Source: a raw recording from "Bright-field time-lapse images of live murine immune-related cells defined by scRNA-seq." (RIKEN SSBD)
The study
The depositors filmed single live mouse cells in bright field, then isolated each with an automated cell picker and profiled it by single-cell RNA sequencing, which gave its type. One set covers three cell lines (T cell, leukemia, hematopoietic progenitor); the other covers primary blood CD4+ T, CD8+ T and B cells.

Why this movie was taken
It is one of many single-cell recordings, made so that each cell's label-free images could be paired with a type defined by sequencing. This cell was assigned to the T cell line; the three lines were apparently imaged as a mixture (inferred from the file name). No treatment or control is recorded; medium, temperature and substrate are unknown. Greyscale transmitted light, Nikon Ti2-E inverted microscope, 20x objective, one focal plane; brightness is optical contrast and depends on focus, not a reporter. 30 frames, 1 min apart, 0 to 29 min. The field is a 32 x 32 µm crop, enlarged 4x to 0.08 µm per pixel, with fixed contrast and no frames dropped or averaged. It appears to be re-centred on the cell in each frame, so travel cannot be read.

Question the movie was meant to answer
What do the shape, outline and internal texture of this cell look like over 29 min, and do they change?

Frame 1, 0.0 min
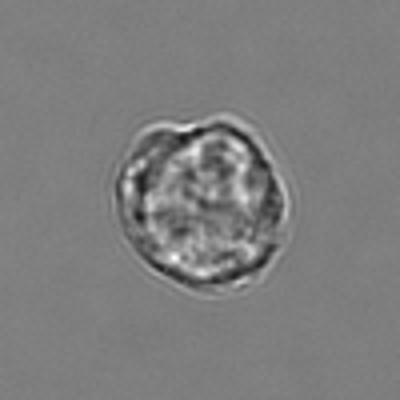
This is a single mouse T-line cell, a proliferating relative of the blood lymphocyte. In such cells a large nucleus typically fills most of the volume, wrapped in a thin layer of cytoplasm holding mitochondria, vesicles and ribosomes. Beneath the membrane, an actomyosin cortex sets the outline: tension rounds the cell, while local actin growth or weakening of the cortex lets the surface ruffle or bleb. The cell carries no label, so contrast comes from refractive index and focus. The recording asks how much shape and texture change over 29 min in a cell whose type is fixed afterwards by sequencing.

At the start the cell is intact and roughly round, about 13-14 µm across, well above the 6-8 µm of a resting mouse T cell and consistent with a growing line. Its cortex is not evenly rounded: a shallow notch separates two broad bulges, and on the opposite flank the dark rim is interrupted beside a pale margin, possibly a low ruffle or bleb. The mottled central region is probably the nucleus, with overlying cytoplasm, and its dark patches could be chromatin or nucleoli. Beneath one bulge, a wider cytoplasmic crescent holds bright granules, perhaps vesicles or lipid droplets. One frame cannot tell whether these bulges are active.

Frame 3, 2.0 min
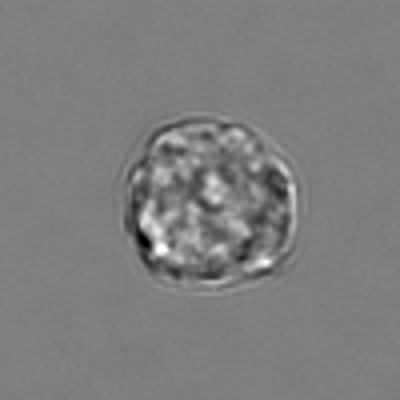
The cell's surface is remodelling within a minute, which partly answers whether the starting bulges were active. The notch between them is gone by 1 min, when a new indentation sets off a low bulge on the opposite flank. By 2 min shallow shoulders on both sides frame a broad dome, while the cell stays about 13-14 µm across. Similar size with shifting contours suggests the cortex is redistributing its contents rather than swelling. Local actin growth or uneven myosin tension probably drives this. In other cells, blebs expand for about 10-30 s and retract over 1-2 min (PMC4632591), so single events could be missed between frames.

The interior also changes: the granular crescent loses its clear border, and mottling spreads almost to the edge. Part of the mottled pattern carries over from each minute to the next, however, so a complete roll is unlikely here. Organelles drifting through the focal plane, a slight tilt of a loosely attached cell, or a focus shift, which could also thin the dark rim, would explain the partial change better than chromatin reorganising.

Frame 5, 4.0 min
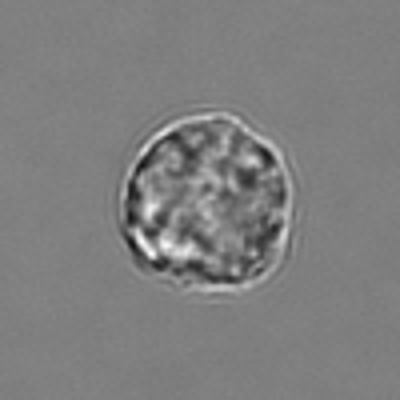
The cortex keeps deforming locally without changing the cell's overall size. By 3 min the shoulders beside the dome have smoothed out. The indented flank on one side has filled into a rounded bulge over a pale, texture-poor zone, while the opposite flank has flattened. By 4 min that bulge has given way to a shallow dent and the flattened flank is rounded again. Filling and retreat within about 2 min fits a low bleb: cytoplasm pushes out where the cortex is weak, then rebuilt actomyosin pulls it back. Rolling could mimic this, and no membrane gap is resolved. The cell remains about 13-14 µm across.

At 3 min a bright arc and dark crescent edge a rounded central region, probably the nucleus with organelles crowded along one side. The arc breaks up by 4 min. This brief return of a crescent supports rotation or organelle movement over chromatin remodelling, though the newly bright rim suggests focus also shifted.

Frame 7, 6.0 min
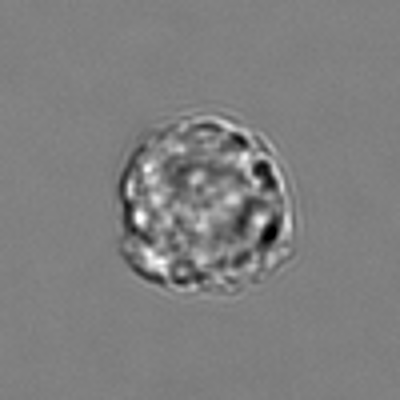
The cortex is now pushing out angular, thin protrusions as well as rounded bulges, which makes blebbing alone a weaker explanation for the restless outline. By 5 min a straight-edged flap about 6 µm long and 1.5-2 µm deep lies along one side, bounded inside by a dark line. It runs from a blunt point to an indentation, with a small rounded bulge just beyond. A minute later the point and the flap's inner line have gone, the indentation has filled, and a thin, pale margin ends in a low corner outside the dense cell body. Points and sheet-like edges suggest ruffles driven by branched actin, as in other lymphocytes, although a bleb or fold seen side-on could look similar. The cell remains about 14 µm across.

Compact dark bodies now line the inside of the pale margin, and a ring 1-2 µm wide sits near the edge of the adjoining flank. The bodies are probably organelles crowded beside the nucleus; the ring could be a vacuole, a macropinosome or a defocused granule, since its formation was not seen.

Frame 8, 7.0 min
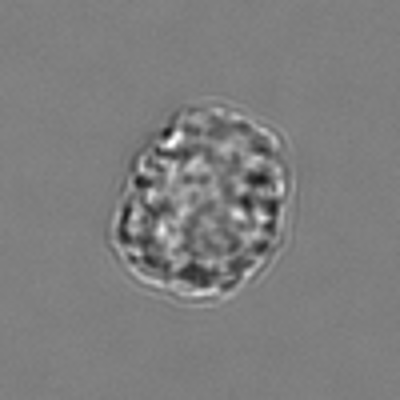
The cell has drawn in its thin corner and become slightly oval, so its cortex is now changing the overall shape as well as local bulges. The low corner seen at 6 min is gone within a minute, leaving only a narrow pale edge there. One flank has flattened into a slanted, stepped side with a small notch, while the cell spans about 15 µm lengthwise and 13 µm across. Uneven actomyosin tension could squeeze that flank and push cytoplasm toward the ends. A brief elongation like this need not mean polarisation for migration, and a rolling, non-spherical cell could look the same.

The large dark bodies beside the former margin have given way to smaller patches spread around much of the periphery, surrounding a finer-textured centre that is probably the nucleus. The ring is no longer visible, but that does not show a vacuole fused or collapsed: rotation could have moved it out of focus, and the rim's shift from dark to bright along one flank suggests the focal plane also changed.

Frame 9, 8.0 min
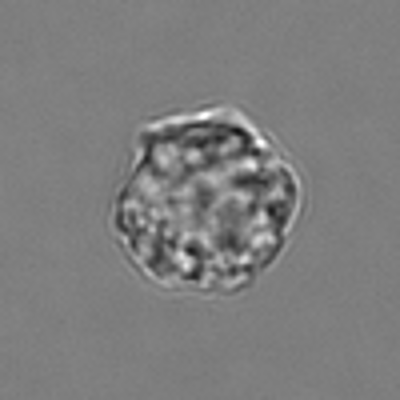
The cortex has raised a broad, angular fold along one end of the cell, the strongest sign so far that it ruffles as well as blebs. Within a minute a pale margin about 10 µm long and only 1-1.5 µm high has appeared, drawn into a peak and a second, blunter corner. It lacks the granular texture of the cell body and is bordered inside by a dark arc. Exclusion of organelles, with sharp corners, fits a thin sheet pushed out by branched actin; a rounded bleb under fluid pressure explains it less well. Brightness at this edge is partly optical, and a fold already present could have rolled into view.

The elongation at 7 min was transient: the dense body is nearly round again, about 13-14 µm across, and the stepped flank has smoothed. Inside, the large peripheral dark patches have broken into finer granules, while pale rounded bodies, perhaps vesicles, lie under the fold; their origin was not seen.

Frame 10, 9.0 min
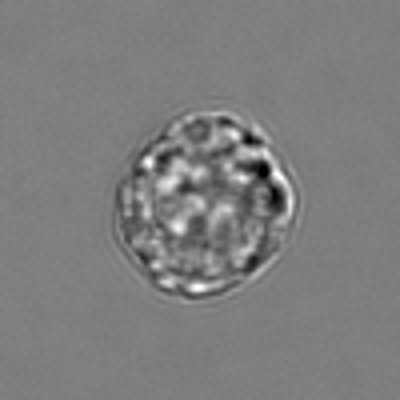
The cell has lost its angular fold within a minute, which fits a short-lived actin ruffle better than a stable protrusion. A rounded dome about 8 µm wide now occupies that end, and granular cytoplasm reaches almost to its edge, where the sheet had excluded organelles. Actin disassembly and cortical tension probably drew the sheet back, although it could have folded over the cell or rolled out of view. The whole cell remains about 14-15 µm across.

Inside the dome lies a round, ring-like body just under 2 µm wide. Ruffles in other cells can close into macropinosomes, but no closure was seen here, and it could equally be a vesicle coming into focus or the ring from 6 min returning.

Very dark bodies with a bright edge now crowd one flank, probably clustered organelles, their contrast perhaps sharpened by focus. Bright granules lie at the opposite end from the dome, outside a rounded central region 9-10 µm wide, probably the nucleus. Such broad rearrangement again suggests rolling as well as organelle movement.

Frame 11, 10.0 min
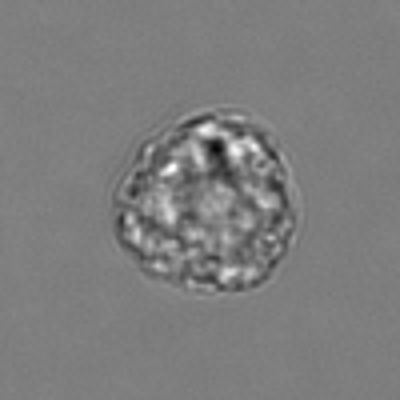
The cortex has absorbed the dome into a broader contour and creased a different flank, so the site of remodelling keeps moving around the cell. Within a minute the dome's shoulders have smoothed, while a narrow cleft now runs about 1.5 µm inward between a pale, thin-edged margin and a granule-filled bulge. This could be a surface fold where a ruffle meets the cell body, or a local actomyosin constriction. It is too shallow and one-sided to suggest division. The cell, now a rounded triangle, remains about 14-15 µm across.

The dark cluster along the flank and the ring in the dome are both gone. A single dark body with a tail toward the cell centre lies deeper beneath the former dome, but it cannot be traced to either. Fine granules now surround a smoother central patch, probably nucleus, whose border is lost. Rolling would explain such a complete change better than organelle transport alone, while the loss of the bright rim suggests some focus change too.

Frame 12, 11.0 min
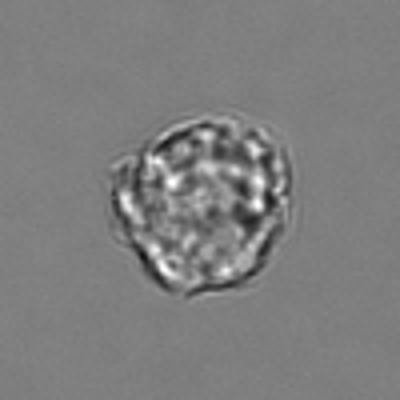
The cortex has raised another thin, cornered fold on the flank that was creased at 10 min, so ruffling recurs there instead of simply smoothing out. The cleft is gone. In its place a flap about 6 µm long and 2 µm wide stands off the body with a free corner, bounded inside by a dark arc. Branched actin probably pushed it out, perhaps by extending the pale margin beside the old cleft. Unlike the fold at 8 min, it holds a bright streak, so it may contain some cytoplasm or overlap the body; a bleb or rolled fold remains possible. A thin double edge lines the opposite flank, and the rim ends are offset at a small notch at the base. The cell remains about 14 µm across.

The tailed dark body is no longer visible. Dark bodies and bright granules now curve around one side of a finer-textured centre, probably organelles beside the nucleus, again suggesting rolling. The sharper dark rim indicates some focus change too.

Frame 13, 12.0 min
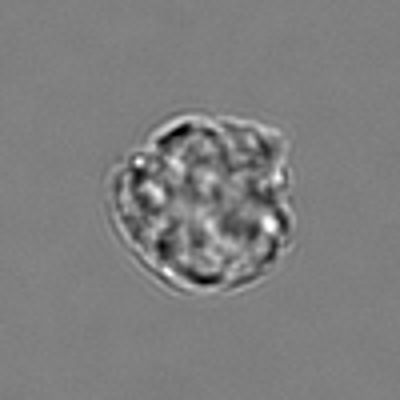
The cortex now has two protruding regions at once: the flap seen at 11 min has lost its free corner, while a new angular lobe has appeared on the far side of the adjoining dome. The flap's flank is now a rounded bulge with coarse, granular contents, set off from the dome by a notch holding a bright bead about 1 µm across. Cytoplasm may have filled the flap, or the sheet may have settled back against the body.

The new lobe is about 5 µm across, with a thin pale edge drawn to a corner and a concave flank below it. The corner suggests branched actin, but granular texture extends well into the lobe, so it could be a ruffle overlapping the body or a bulge with a ruffled rim. The offset rim at the base has smoothed, and the cell remains about 14-15 µm across.

The curved band of organelles has scattered into isolated bodies, and no nuclear border can be followed. Rolling could contribute, as could defocus, since the rim has turned from mostly dark to bright.

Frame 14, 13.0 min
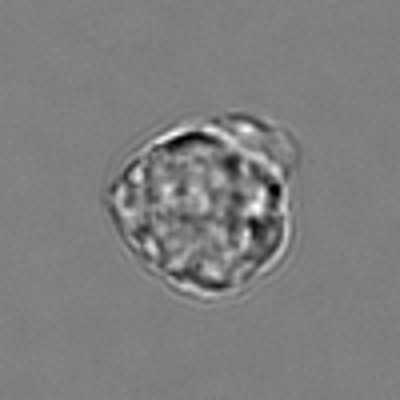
The cell has replaced its angular lobe with a smooth, rounded cap, so a bleb is now the better reading at this site than the cornered ruffle favoured at 12 min. The cap is about 8 µm long and 2-2.5 µm high. It is pale and nearly free of granules apart from one bright spot, and a continuous rim separates it from the organelle-rich body. Fluid cytoplasm probably pushed membrane outward, leaving organelles behind, and the rim could be the older cortex at the bleb's base. A curved ruffle overlapping the body could look similar, and inflation itself was not seen.

Across the cell, the notch and its bead are gone, and that flank now tapers to a blunt point, perhaps through local actin growth or uneven tension. The body remains about 14 µm across.

The scattered bodies have given way to a finer-textured centre, probably the nucleus, with coarse organelles mainly along the flank below the cap. Rolling or focus change could contribute to this.

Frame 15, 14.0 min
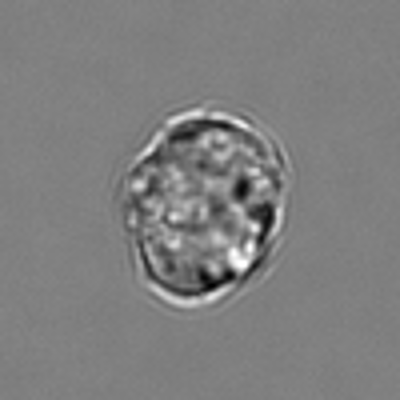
The cell has merged the separate cap into its main outline, which fits a bleb being absorbed within about a minute. The rim at the cap's base is gone, and granular cytoplasm now extends into a smooth, broad dome there, with only a thin double edge on its shoulder. In other cells, the old cortex under a bleb breaks down while a new one forms beneath its membrane (PMC12699424), letting organelles enter; retraction of the cap or a ruffle settling onto the body could look similar.

The blunt point across the cell has also gone, leaving a flatter flank, so it was not a lasting polarised tip. The body is again oval, about 15-16 µm by 13 µm, as at 7 min; uneven cortical tension or rolling could explain this.

Coarse dark bodies and a bright cluster about 2 µm wide line one lower flank, probably organelles or vesicles beside the nucleus. They lie on roughly the same side as those at 13 min, but the rest of the interior pattern no longer matches and individual bodies cannot be paired, so organelle movement, tilting and rolling all remain possible.

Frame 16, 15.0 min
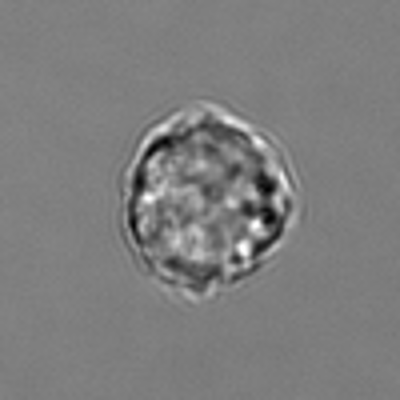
The cell has rounded up again while its cortex raises several small, angular projections, so the 14 min elongation was also transient. The dense body is now about 13-14 µm across. Over the former dome, a pale, organelle-poor margin about 1-1.5 µm wide rises to a low peak and runs down the adjoining flank to a blunt corner. The smooth opposite end has been replaced by a flatter base with a nub about 2 µm wide, where the rim is interrupted. Angular edges favour thin actin ruffles, perhaps with cortical tension drawing the body back beneath them; small blebs remain possible, especially at the nub.

Coarse dark bodies still line the same flank, and the bright cluster now appears as two spots, probably vesicles or organelles shifting slightly. That continuity leans against a large roll, but it is weak evidence, because the texture elsewhere in the cell has changed. Much of the outline change is probably cortical remodelling, though tilting or defocus could contribute.

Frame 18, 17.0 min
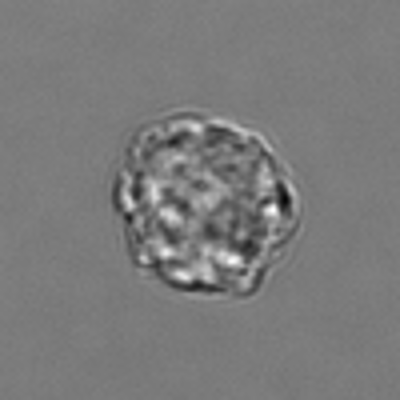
The cortex has gone from one broad margin to several small bulges at once, suggesting that it yields at many independent sites rather than along one leading edge. At 16 min a straight, pale margin runs down the flank beneath the dark bodies to the base, ending in a blunt corner, probably a ruffle or a fold under tension. A minute later a cleft interrupts that flank, between a rounded bulge about 5 µm long and a smaller lobe near the base. Another small bulge has appeared across the cell, and a notch marks the other side of the base. Rounded outlines favour small blebs separated by tighter cortex, although folded ruffles could look similar. The cell remains about 15 µm across.

The dark bodies keep roughly their side at 16 min, while bright elongated bodies appear opposite. By 17 min most of this pattern has broken up, leaving one dark body inside the bulge. Organelles may have shifted or the cell tilted; the thinner rim also suggests some focus change.

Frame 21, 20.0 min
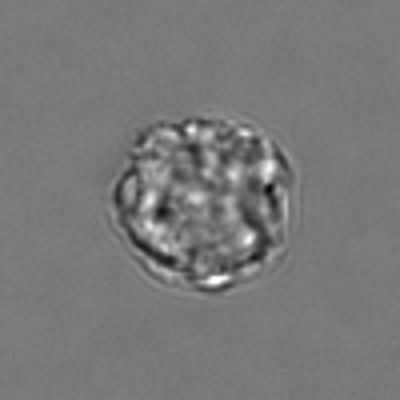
The cortex draws out first one end and then the other, and loses both, again without establishing a lasting front. By 18 min the separate bulges have given way to a smoother oval, about 15-16 by 13.5 µm, whose base tapers into a blunt nub 3-4 µm wide. At 19 min the nub is gone and the opposite end rises into a broad peak. Its granular contents suggest a cytoplasm-filled protrusion, perhaps shaped by actin growth and uneven tension, rather than a thin sheet alone.

By 20 min the peak has disappeared and the cell is nearly round, about 14 µm across. A pale margin roughly 1 µm wide now borders the lower flank and base outside a dark arc, probably a low ruffle or shallow bleb. A pale oval on one side could be a small bleb or a vacuole.

Paired dark and bright arcs edge one side of a rounded centre at both 18 and 19 min, probably the nucleus, so the cell held its orientation roughly as the peak rose. That border is lost at 20 min and the interior no longer matches, so rolling or focus change may contribute to the apparent retraction.

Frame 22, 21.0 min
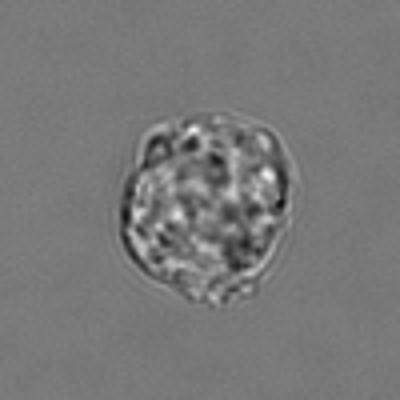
The cortex has settled along one flank while a rough projection forms at the base, so remodelling continues at separate sites. The pale margin outside the dark arc on the lower flank is gone, and a smooth, continuous rim now follows the cell body there; a low ruffle or shallow bleb was probably drawn back. At the base, a granular, ragged protrusion about 6 µm wide and 1-2 µm high has replaced the smooth bright edge. Its irregular outline favours a folded actin ruffle over a single inflated bleb, though a cluster of small blebs could look similar. The cell is now slightly oval, about 15-16 by 13-14 µm.

The pale oval on one side is gone, and a dark-rimmed loop about 2 µm wide sits in a new bulge on the adjacent shoulder. It could be the same bleb or vacuole carried round by rolling, or a new one. A bright spot and dark body lie on the opposite flank much as a minute earlier, but the rest of the interior looks unrelated to the previous frame, so they may not be the same bodies and rolling cannot be excluded.

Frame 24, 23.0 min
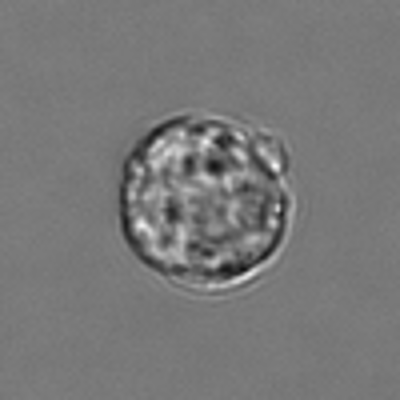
The cortex first puckers around much of the cell, then rounds it up so that only one small projection remains distinct. At 22 min the cell is faceted and about 14-15 µm across: the ragged base has gone, a low peak rises at the opposite end, and a pale, cornered margin runs from it down one shoulder and flank. Several ruffles at once would fit, with branched actin lifting the corners.

By 23 min the peak and most of that margin are gone, and a smooth dark rim encloses a nearly circular body about 13-14 µm across. Even actomyosin tension probably drew the folds in, although rolling could hide some. On the formerly cornered shoulder, a bulge about 4 µm long and 2 µm high is set off by a dark line. It could be a small bleb above its old cortex, or the remnant of the ruffle.

The smoothest texture, probably over the nucleus, lies to one side of the cell at 22 min but near its middle a minute later, about 4 µm away, with dark bodies beside it. That suggests a tilt, a partial roll or organelles moving across the focal plane.

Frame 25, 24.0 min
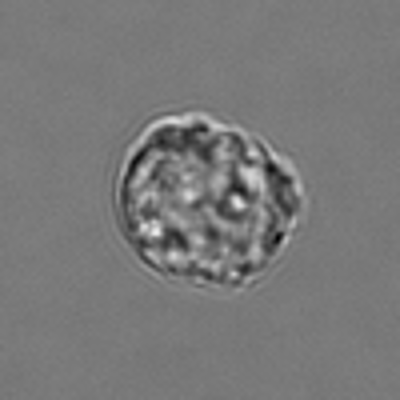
The cortex has lost the even, rounded outline of 23 min within a minute, so that rounding was another brief state rather than the cell settling. The small shoulder bulge is gone as a separate body. A blunter, broader swelling about 7 µm long and 1.5-2 µm high now occupies the adjoining flank, stretching the cell to about 15 by 13-14 µm. The first bulge may have spread sideways as its edge detached from the cortex, or it may have been drawn in while a new one formed nearby. Dark, textured material fills the swelling, so it is not a clear, freshly inflated bleb; a folded ruffle is also possible. The end next to it is now shallowly scalloped, which fits low ruffles or uneven tension.

A bright cluster sits on the opposite flank close to where one lay a minute earlier, but the rest of the interior does not match, so a roll cannot be ruled out as the way the bulge changed place. A bright spot with a dark surround, about 2-3 µm across, has appeared deeper inside, perhaps a vesicle or vacuole; the brighter rim suggests focus shift could have revealed it.

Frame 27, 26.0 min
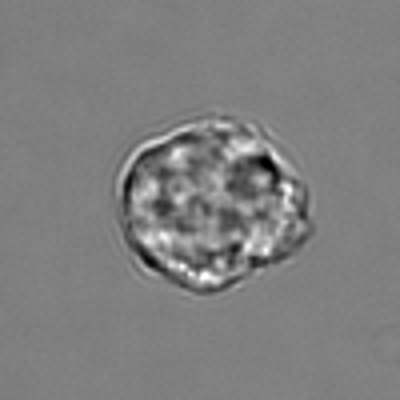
The cortex pulls in the broad swelling of 24 min and, within two minutes, builds an angular protrusion lower on the same side, so this flank is active repeatedly without yet forming a stable front. At 25 min the cell is about 14 µm across and squarish: that side is flattened between two small granular lobes, and a notch marks the base. By 26 min the side carries a two-cornered projection about 6-7 µm long and 2 µm high, stretching the cell to about 16 by 14 µm. Corners favour actin-driven ruffling, perhaps beginning at the lower lobe, although merged blebs could look similar.

Bright granules line the inner edge of the projection and form a crescent along the base, probably vesicles or organelles displaced around the finer-textured nucleus. A dark body lies near the upper part of the active flank in both frames, but its shape and the surrounding texture differ, so it cannot be followed with confidence and does not exclude a roll; its sharper contrast may partly reflect focus.

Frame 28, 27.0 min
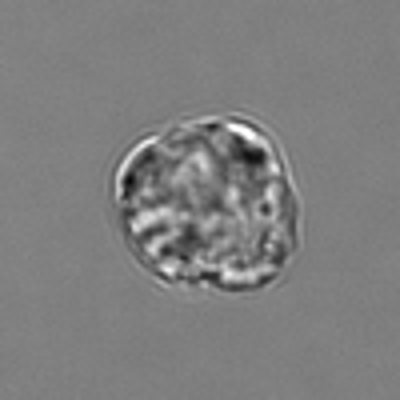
The cell has drawn in its two-cornered projection within a minute, so this flank again failed to hold a front. Only a thin, organelle-poor margin about 1 µm wide remains there, probably a collapsed ruffle, its actin disassembling as cortical tension pulled the sheet back. The cleft between the projection and the base has filled with a rounded bulge about 5-6 µm wide, lined by bright granular material. Cytoplasm squeezed from the retracting flank could have pushed into it, although a spreading ruffle, tilt or roll would look similar. The base beside it is ragged, and the rim is now offset at a small notch on the opposite shoulder. The cell is again about 14-15 µm across.

A dark body lies near the upper part of the active flank, as at 26 min, but little else inside the cell matches the previous frame. The granular crescent has broken up into bands on the far lower flank. Shifting organelles, a change of focus and a turn of the whole cell could each produce this.

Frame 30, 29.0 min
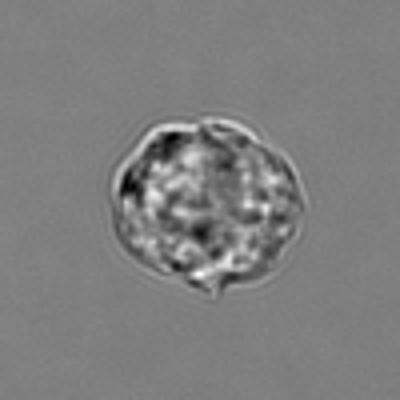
The cortex narrows the bulge at the base to a point, ending the recording still active and without a lasting front. At 28 min the thin margin on the active flank is replaced by a dent above a small lobe, while the basal bulge, still lined by bright granules, lies nearer mid-base. By 29 min the dent has largely filled and the base ends in a spike about 1-2 µm long. Actin bundling or the folded remnant of a retracting ruffle could form it; a bleb would be rounder. A notch now splits the opposite end between two low bulges, and the cell measures about 15 by 13-14 µm.

From 27 to 28 min much of the interior pattern carries over, so a large roll is unlikely then and the dent is probably real cortical movement. By 29 min little but the dark patches on the shoulder away from the active flank still matches. They may be organelles, but they lie just inside a bright rim, where optics alone also darken the cell.

Over 29 min the outline and texture changed repeatedly, but size stayed similar, with no division, sustained polarisation or obvious death. Ruffling mixed with occasional blebbing remains the likeliest explanation.

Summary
A mouse T-line cell keeps its shape through a contractile actomyosin cortex around a large nucleus and thin cytoplasm. Tension rounds it, while local actin growth or cortical weakening lets the surface push out. This cell never settled. It was roughly round with two bulges at 0 min and had changed its outline within a minute. A straight-edged flap appeared at 5 min. A thin, cornered fold, probably an actin ruffle, rose at 8 min and was gone by 9 min; another flap appeared at 11 min. At 13 min a smooth, organelle-poor cap stood off the body, probably a bleb, and had merged into the outline by 14 min. A ragged projection marked the base at 21 min, the cell rounded briefly at 23 min, and a two-cornered projection came and went at 26-27 min. The recording ended with a basal spike at 29 min. Between these events cortical tension probably restored the body, about 13-16 µm across throughout. The interior texture also changed almost completely within most minutes, through some mixture of organelle movement, rolling and focus change.

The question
The movie answers this clearly for outline, partly for texture. The cell is round to slightly oval, with a rim repeatedly interrupted by folds, bulges and notches; outlines resemble each other for about 2 min and hardly at 3 min. Frames at 0, 8, 13, 21 and 29 min show this range; 1 and 23 min are among the roundest, 7 and 14 min the most elongated. Projected area was about 6% smaller in the first three frames, perhaps through focus, then showed no trend, and no division, lasting front or obvious death is seen. The interior is mottled, with coarse dark and bright bodies around a finer-textured centre that is only sometimes distinct. On average, successive frames match inside hardly better than frames many minutes apart; the clearest carry-over is at 0-2 and 27-28 min. A leukaemia-line cell and another T-line cell from the same dataset keep their interior pattern better, so the sampling rate alone does not explain this. One focal plane cannot separate organelle movement from rolling or defocus, and dark patches beside a bright rim are partly optical. Re-centring hides migration, and one cell cannot show which features identify a T line.

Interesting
1. The cell may use two kinds of protrusion: cornered sheets (8, 11 min) and a smooth cap (13 min). This could mean that branched actin and cortical pressure alternate. Confidence is moderate. In primary T cells, reducing Arp3 disrupts lamellipodia and brings out blebs (PMC7028084), so the two may compete. Image labelled F-actin and membrane every few seconds, then inhibit Arp2/3, which should replace sheets with more blebs, or myosin II, which should reduce blebs.

2. Protrusions appear at many sites without one winning, even on the flank active at 24-27 min. The cell may lack a stable polarity cue, perhaps because adhesion or chemokine is missing. The absence of a lasting front is fairly certain; the cause is a guess, and rolling could move a persistent site around the outline. Compare bare with ICAM-1-coated surfaces, with and without chemokine, tracking the uropod and uncropped position.

3. Ring-like bodies 1-2 µm wide appear at 6 and 9 min, and a similar loop at 21 min. They could be macropinosomes formed by closing ruffles; primary mouse T cells do take up fluid this way and use it to grow, but their macropinosomes are put at about 0.2-1 µm (PMC6954116), smaller than most of these rings. Confidence is low, since no closure was seen and a defocused granule can look like a ring. Add fluorescent dextran and image in three dimensions, with a macropinocytosis inhibitor as control.

